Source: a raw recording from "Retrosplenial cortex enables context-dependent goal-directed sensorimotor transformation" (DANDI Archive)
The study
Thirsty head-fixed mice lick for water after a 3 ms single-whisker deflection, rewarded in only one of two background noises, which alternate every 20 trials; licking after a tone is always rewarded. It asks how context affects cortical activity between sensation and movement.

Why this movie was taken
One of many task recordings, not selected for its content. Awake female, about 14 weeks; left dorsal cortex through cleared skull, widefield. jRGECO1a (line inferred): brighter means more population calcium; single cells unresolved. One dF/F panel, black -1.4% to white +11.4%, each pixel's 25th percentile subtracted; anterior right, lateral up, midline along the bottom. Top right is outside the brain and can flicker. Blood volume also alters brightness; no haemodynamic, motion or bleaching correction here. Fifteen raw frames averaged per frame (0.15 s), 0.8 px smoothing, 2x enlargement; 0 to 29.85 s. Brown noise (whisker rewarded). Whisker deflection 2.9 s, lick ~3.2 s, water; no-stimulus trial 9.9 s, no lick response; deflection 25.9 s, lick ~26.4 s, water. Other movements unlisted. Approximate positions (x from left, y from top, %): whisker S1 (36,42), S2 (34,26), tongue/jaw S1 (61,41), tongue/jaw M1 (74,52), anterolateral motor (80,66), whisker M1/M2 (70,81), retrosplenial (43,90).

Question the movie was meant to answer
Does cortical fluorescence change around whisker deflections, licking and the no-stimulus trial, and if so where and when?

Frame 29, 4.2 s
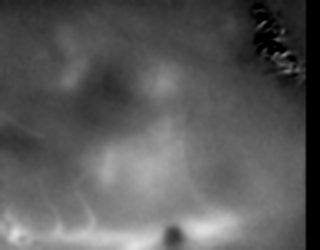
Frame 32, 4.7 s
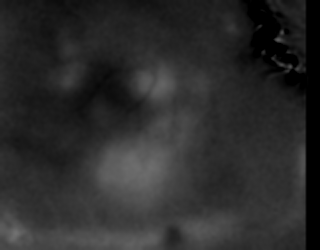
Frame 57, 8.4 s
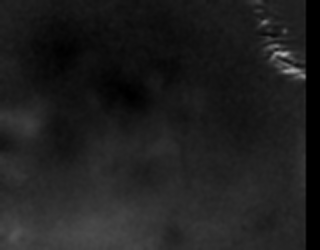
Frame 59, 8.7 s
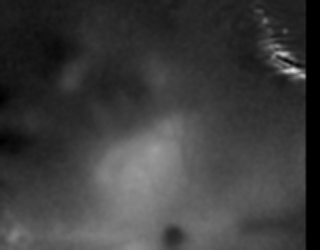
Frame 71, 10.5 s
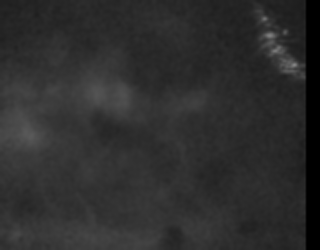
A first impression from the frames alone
A recurring limb-plus-lip state without frontal motor activity, suggesting a stereotyped act such as bringing paws to the mouth. Seen: in three episodes the limb field and a separate lip/snout patch stay active while tongue/jaw M1 and anterolateral motor cortex have faded or are fading. In the second and third, the limb peak is anterolateral, probably forelimb. In all three, signal outside the brain turns dark, and a bright line appears at the anterior image edge in several of these frames, suggesting a shared displaced posture. Two episodes follow rewarded licks by about 1 s, but the 22.1 s episode has no listed lick. Inference: this may be paw-to-face contact, grooming or a held posture, with touch feedback outlasting motor drive, rather than a tail of licking. The notes treat each persistence separately.

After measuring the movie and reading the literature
Snout and limb cortex outlast frontal licking activity
In one mouse, cortical patches that probably sense the snout and limbs stayed bright for a fraction of a second longer than frontal licking areas at the end of four of six movement bouts, but nothing in the movie shows that the mouse was bringing its paws to its mouth.

What could not be tested comes first: there is no paw or face video, no lick train after the first lick and no blood or motion correction. The behaviour is therefore unknown, and 'lip' and 'limb' are positional guesses.

The first reader saw three bouts end with a compact patch behind tongue/jaw cortex, and the limb field, still bright after frontal cortex faded. The pattern is there. The excess of lip and forelimb over frontal signal has its three largest excursions at 4.8, 22.2 and 27.6 s. When frontal signal halves, this excess is present in 3 of 3 bouts here, 1 of 3 in the same mouse's other session and 0 of 9 in three other mice. It is a feature of one mouse in this sample.

At 22 s the lip patch rises while frontal signal falls, which calcium decay alone does not explain. The first bout is a slower fall, and in the third all areas fall almost together.

The stronger description mostly fails. Frontal signal reaches baseline only at the end of the first bout; in the other two it is still 1.7-5.2% in the named frames. The limb focus is forelimb-like in the last two bouts but more medial and posterior in most of the first, whose map resembles ordinary limb bouts more than it resembles the second. The dark corner outlasts the brain pattern, and the bright edge is equally present at rest. Neither marks a shared posture.

Against my ordinary reading: consistency within this mouse is striking, lip and limb coincide more than chance in both its sessions when patch position is optimised, and PB186 shows patch-limb coincidence, though beside tongue/jaw cortex. Against a neural frontal 'absence': in the tdTomato mouse frontal brightness drops 2-3% after licks, and the raw index reaches 2.2. That animal has severe edge shading, but no lip patch, so the patch is probably calcium.

I think two separable sensory components, each also seen alone, overlap at the end of drinking or body movement. A paw brought to the mouth is possible but unshown; published hand-mouth handling engages forelimb and oral motor cortex, although in feeding.

The paper's passages describe stimulus-aligned averages and whisker, jaw and pupil tracking, not this phase. The nearest opened paper, PMC7332290, already links limb, face and frontal cortex with licking. Only the short post-frontal phase in one mouse is left as new. Session-wide video with blood correction would decide it.

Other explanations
Needed tests that could not be run: paw/face video, lick train after the first lick, haemodynamic and motion correction, isosbestic or reflectance channel.
1. Paw-to-mouth contact, face wiping or holding the spout, with touch outlasting motor drive (about 18%). For: forelimb-like limb peak with lip in episodes 2 and 3, lip rise in episode 2, recurrence in the same mouse. Against: no behavioural evidence; episode 1 has another limb peak; one of three bouts in the other session; published hand-mouth handling engages forelimb and oral motor cortex (PMC13104950; PMC12136752 abstract), although for food and perhaps outside our frontal ROIs.
2. Frontal dimming by blood, motion or stray light makes frontal cortex look quieter (about 15% as main cause, likely contributory). For: tdTomato frontal falls 2-3% after licks, and the frontal-subtracted index reaches 2.2 there; vessel and corner changes in PB176. Against: that control has extreme edge shading and begins at lick onset; no lip patch in it.
3. Pure indicator decay after a shared peak (about 5% for all; good for much of episode 3). For: near-shared decay in episode 3 and at 25.2 s in the other session. Against: episode 2 lip rise; episode 1 ratio.
4. Unlisted licking at 20-22 s, making episode 2 another post-lick tail: plausible as tongue/jaw S1 and frontal exceed 6% at 21.6 s, untestable here; counted within the best explanation.

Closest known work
Nearest opened: PMC7332290 (passages): head-fixed mice, widefield GCaMP correlated with tongue, whisker and hindlimb video gives a limb and facial network extending into frontal licking areas, and licking bouts come with large cortical signals. Same: limb, face and frontal cortex together in lick tasks. Left as new: only the brief lip-plus-limb phase after frontal signal falls, in one mouse.
PMC8285666 (opened, passages): same type of task; limb/trunk areas join a gradual rise before licking; differs in timing.
PMC9671502 (opened, passages): frequent paw and lick movements correlated with rewarded pulls in widefield sessions; looks before movement.
PMC13104950 (opened, passages): forelimb and lateral oral-manual motor cortex fire during food handling; spikes, motor areas active.
PMC12136752 (opened, abstract only): rostral forelimb-orofacial area supports hand-to-mouth feeding.
PMC10255067 (opened, passages): ALM units in licking and forelimb pulling.
PMC10097678 (not opened, abstract from search): forelimb proprioception with widefield.
Ten searches, three naming grooming as a main topic, found no report of this exact sequence; absence from a limited search is weak evidence.

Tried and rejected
First edge ROI lay in the black border; replaced. 'Edge line and corner mark one posture' rejected. Raw lip-minus-frontal index is unsafe across movies because it is positive in tdTomato, so local lip contrast was added; the bout count in a check still uses the raw index. Deconvolution at 0.4 and 0.7 s left lip input in episode 2 after frontal input stopped, but depends on the assumed decay. Whole-map matching was not specific because limb signal dominates. Free-position lip ROI raised coincidence in PB186 only near tongue/jaw S1. Excerpting and projection: one 30 s clip per session, so bout counts are small; 0.15 s averaging blurs onset order but cannot create a state lasting 0.45 s or more; percentile subtraction shifts each pixel by a constant and cannot create time courses; clipping affects limb peaks only; uncorrected blood and motion can bias frontal level.

